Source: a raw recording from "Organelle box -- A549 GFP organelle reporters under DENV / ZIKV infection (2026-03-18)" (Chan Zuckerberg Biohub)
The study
Live A549 human lung adenocarcinoma cells, each well carrying one GFP-tagged organelle marker, were imaged in 3D every 6 h on a spinning-disk confocal under four conditions: two uninfected replicate wells, dengue virus and Zika virus. The collection allows organelles and cell shape to be compared across conditions over time.

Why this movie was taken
It is one of 16 uninfected control fields for this marker (wells A2 and B2), from well B2; nobody selected it for what it shows. Left panel: GFP-tagged TOMM70, a mitochondrial outer membrane marker, as the archive's maximum projection, which may not span the whole cell depth; gamma 0.7, fixed contrast, and the brightest parts can saturate. Right panel: label-free phase of the same field, one plane, reconstructed from brightfield. Scale 0.353 µm per pixel. There are only 4 frames, at 0, 6, 12 and 18 h after the first; cells can move, divide or detach unseen between them. No correction for bleaching, drift or focus was added. The predicted nucleus and membrane channels are not shown. Fields of one well may overlap and are not independent replicates.

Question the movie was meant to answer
Without virus, what do the cells and their TOMM70-labelled mitochondria look like over 18 h, as a baseline for the infected wells?

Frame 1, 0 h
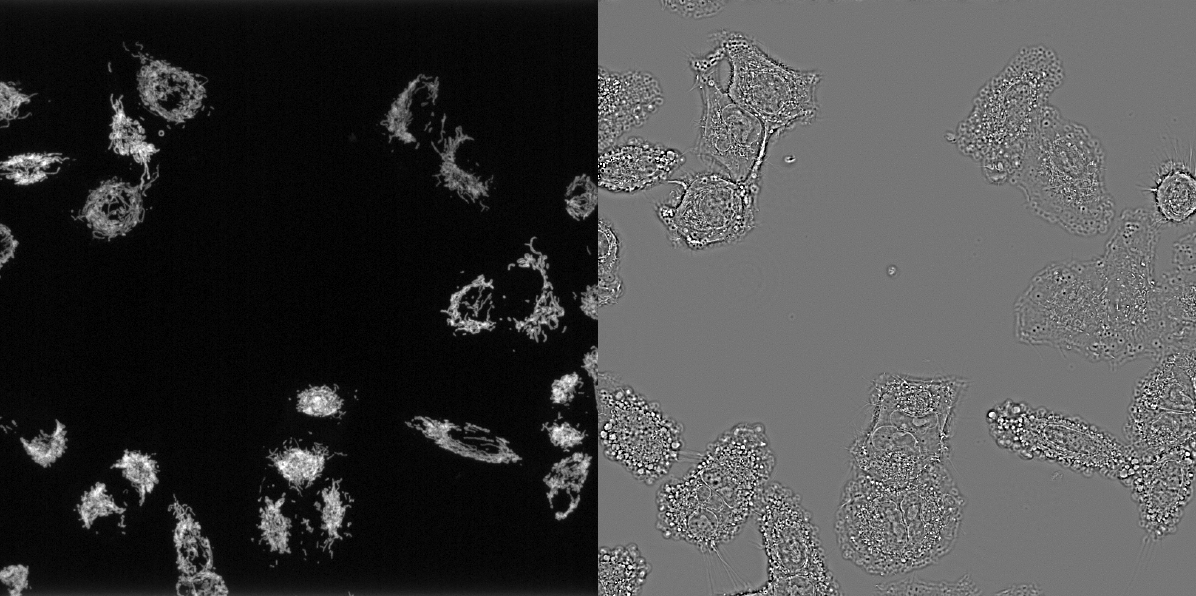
These A549 cells are sparse and attached, with mitochondria arranged mainly as tubular networks beside or around the nucleus. TOMM70 sits in the mitochondrial outer membrane, where it receives chaperone-bound precursor proteins for import, so its GFP tag outlines the organelles but does not report their membrane potential or respiration. In other work, mitochondria move along microtubules and continually fuse and divide. Dengue impaired fusion in A549 cells (PMC4696832) and Zika fragmented mitochondria in neural cells (PMC7785723), which is why an uninfected range is needed.

That range is already wide. Some cells wrap mitochondria around a dark, nucleus-sized space. The elongated cell runs its tubules parallel to its long axis, probably along aligned microtubules. In the lower cluster neighbouring nuclei lie side by side, and each cell packs its mitochondria into a dense cap on the far side of its nucleus, a mirror arrangement that could mark recent sisters. Short pieces and loose tubules fringe those caps, so a few fragments alone would not indicate infection. Phase shows that the cytoplasm spreads well beyond the labelled network, leaving thin margins with few mitochondria; several lower cells are compact, with granular, beaded margins.

Most cells touch neighbours in small islands with open substrate between them, leaving room to migrate and divide. One compact cell at the right edge, with fine fibres radiating from it and TOMM70 dimmer than the field average, has rounded up, possibly for mitosis, though weak attachment could look similar.

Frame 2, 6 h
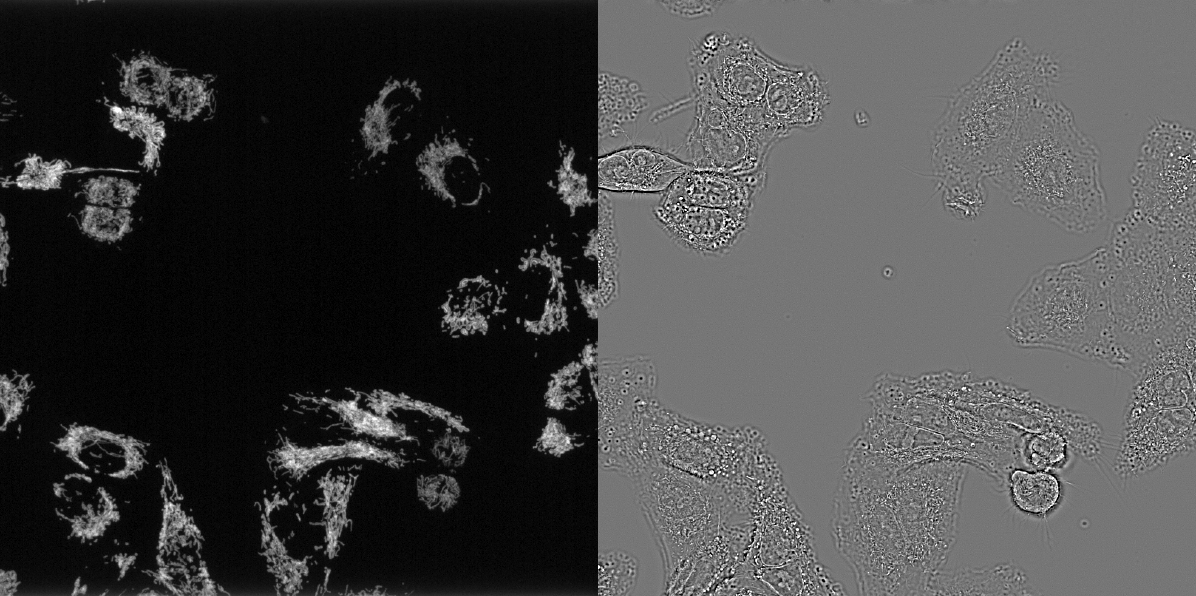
The population is dividing and moving, and the mitochondria are reshaped along with the cells. In the upper-left island, two cells that each held one mitochondrial ring at 0 h now show paired, side-by-side masses; phase shows two nuclei in each place, so both probably divided and shared out their mitochondria. Two small round cells touching in the lower cluster are probably new daughters that have not yet respread. Their TOMM70 is about half as bright as their neighbours', perhaps partly because tall cells extend beyond the projected depth. Their parent cannot be traced across 6 h.

The cell at the left edge has pushed a thin process about 27 µm along the boundary between its island neighbours, with a straight mitochondrial thread inside it, probably on bundled microtubules.

The rounded cell at the right edge appears to have flattened again, and the label there is brighter, which favours mitosis or temporary rounding over dying; a sister could lie outside the field.

Lower cells have stretched, drawing compact mitochondria into parallel bundles, probably along realigned microtubules; one bundle may belong to the already elongated cell, now against the cluster. In one spread cell at centre right, part of the tubular network has given way to shorter pieces while its neighbour stays mostly networked. The fission–fusion balance may therefore differ between cells without virus, though a single snapshot cannot show either process.

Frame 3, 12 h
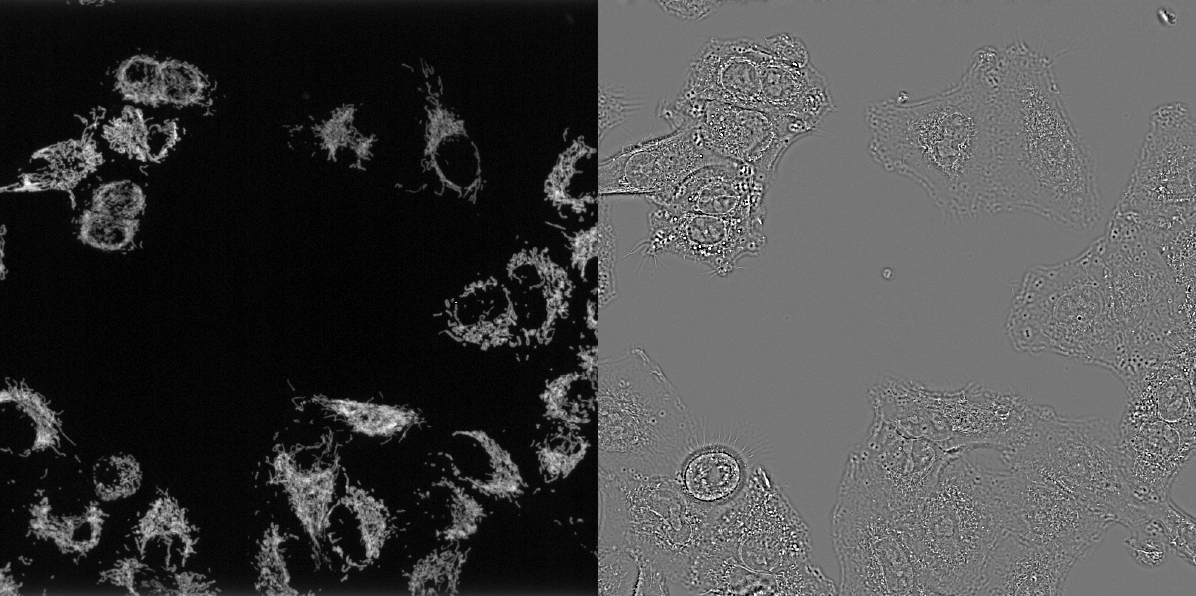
The cells continue to cycle between rounding and spreading, and their mitochondria reorganise with them. The two small round cells in the lower cluster are gone, and two flattened cells now lie nearby with clearly brighter TOMM70 crescents, close to the general level. They are probably the same daughters respread. Together with the right-edge cell, which also brightened on flattening, this fits cell height rather than marker loss as the cause of the dimness, though these cells are not tracked and labelling varies from cell to cell.

In the lower-left cluster, another cell has rounded up, with retraction fibres around it. Its dim mitochondria form a shell of short pieces around an off-centre, label-free zone, and phase shows no sharp nuclear outline like those in its neighbours. It is probably in or near mitosis, when mitochondria are known to fragment (PMC3542011); no chromosomes are marked to confirm this.

The left-edge cell has advanced roughly 9 µm into the upper-left island. Its thin process is gone and its mitochondria now fan out toward the neighbours, so that process pointed the way the cell then moved.

The lower bundles have partly loosened: one stretched cell still aligns its tubules, while a broad mesh now lies below it, probably as cell shape and microtubules rearranged. At centre right, the cell with short mitochondria keeps some beside long tubules curving round its nucleus, and its neighbour now shows more short pieces. Both cells remain spread, so this pattern can occur without obvious cell damage.

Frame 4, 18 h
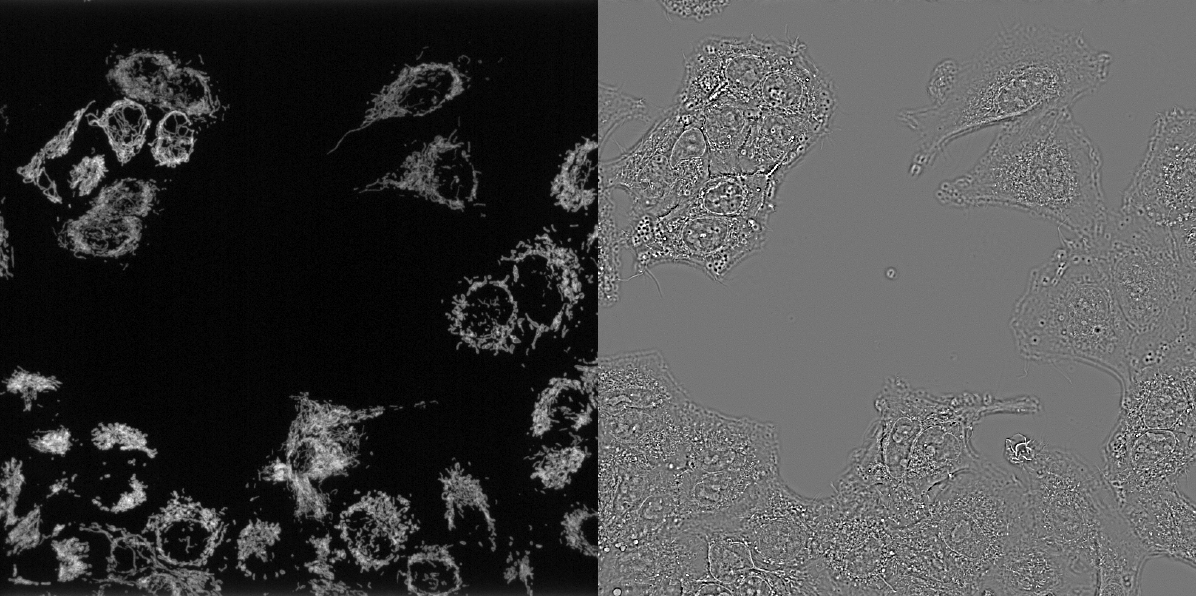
The population is growing more crowded, and the cells keep dividing and changing shape. The rounded cell in the lower-left cluster is gone; a near-continuous sheet covers that area, and compact TOMM70 masses lie nearby. It probably divided and respread, but its daughters cannot be identified. In the middle of the upper-left island, phase shows two cell bodies where one stood, each now with its own mitochondrial ring, which favours another division. The cell that had advanced from the left edge is replaced by two separate mitochondrial masses, an elongated strip and a compact rosette beside a sharply outlined nucleus. It may have divided too, or a neighbour may have moved in.

The two upper cells have narrowed and polarised, and one draws a mitochondrial thread into its thin tail, probably along microtubules. The stretched lower cell has probably joined the dense, overlapping networks beside it, while a narrow process there carries a broken row of short mitochondria.

At centre right, both cells show short pieces again, now more evenly around the nucleus in the left one, alongside connected stretches, and both remain spread. Seeing the pattern at successive time points shows that it recurs, but frames 6 h apart cannot tell a lasting state from repeated brief fluctuations, and its cause is unknown. The uninfected baseline therefore includes fragmented, perinuclear and polarised mitochondria, so infection effects need comparison across many cells.

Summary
The A549 cells cycle between rounding, division and spreading, and their mitochondria take on whatever layout each cell's shape allows. At 0 h they form sparse islands with TOMM70-labelled networks beside or around the nucleus and cell margins with few mitochondria. By 6 h, paired mitochondrial masses replace single rings in the upper-left island, probably after two divisions, and two small round cells have appeared in the lower cluster. By 12 h those round cells are gone and flattened cells lie nearby, a left-edge cell has moved into the island, and a new rounded cell holds a dim mitochondrial shell around a label-free zone. By 18 h it too is gone, the lower area is nearly continuous, and at least one more division is likely in the island. Stretched cells align their mitochondria, probably along microtubules, then lose that order as they respread. At centre right, short mitochondria increase in one cell by 6 h and its neighbour by 12 h, and are seen again at 18 h, perhaps through a shifted fission–fusion balance.

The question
The movie answers the question partly. Uninfected cells stay attached, appear to divide and become more crowded, covering about 45% of the field at 0 h and 62% at 18 h. Nearly all keep well-labelled mitochondria that vary from tubular networks to crescents, rings, parallel bundles and short pieces. The 0, 6 and 12 h frames show rounded cells with dim label; short pieces are present at every time. The typical label brightness falls by about a fifth, through bleaching, flattening or both, while total label rises by about a third, so there is no general loss of TOMM70 or mitochondrial collapse. Three other control fields also become fuller. However, one field sampled every 6 h cannot give rates of division, fission or fusion, and projection obscures networks in tall or overlapping cells. The baseline needs measurements across all control fields, compared at matching times.

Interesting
First, the neighbouring centre-right cells come to share more short mitochondria (6 to 18 h). The change is modest: most label stays in connected stretches, and other cells also show small shifts. They could be sisters, or respond to a common local stress, including illumination. Imaging every few seconds, lineage tracking, DRP1 inhibition and a low-light control would separate these.

Second, at 6 h a straight mitochondrial thread runs along a thin process from the left-edge cell between its island neighbours; by 12 h it is gone and the cell body has advanced the same way. It is probably a leading protrusion rather than a trailing tail, with intercellular transfer only a remote possibility. Imaging every few minutes would show the direction; mixing cells with differently coloured mitochondria, plus a membrane marker, would test transfer.

Third, many lower cells are compact with granular, beaded margins at 0 h, but flatter and more spread later. They may be recovering from plating or a medium change, but the other control fields, including one from the same well, show no comparable field-wide decline in granularity, so a local change or focus could explain it. Measuring cell area across control wells at different times after plating would test it.

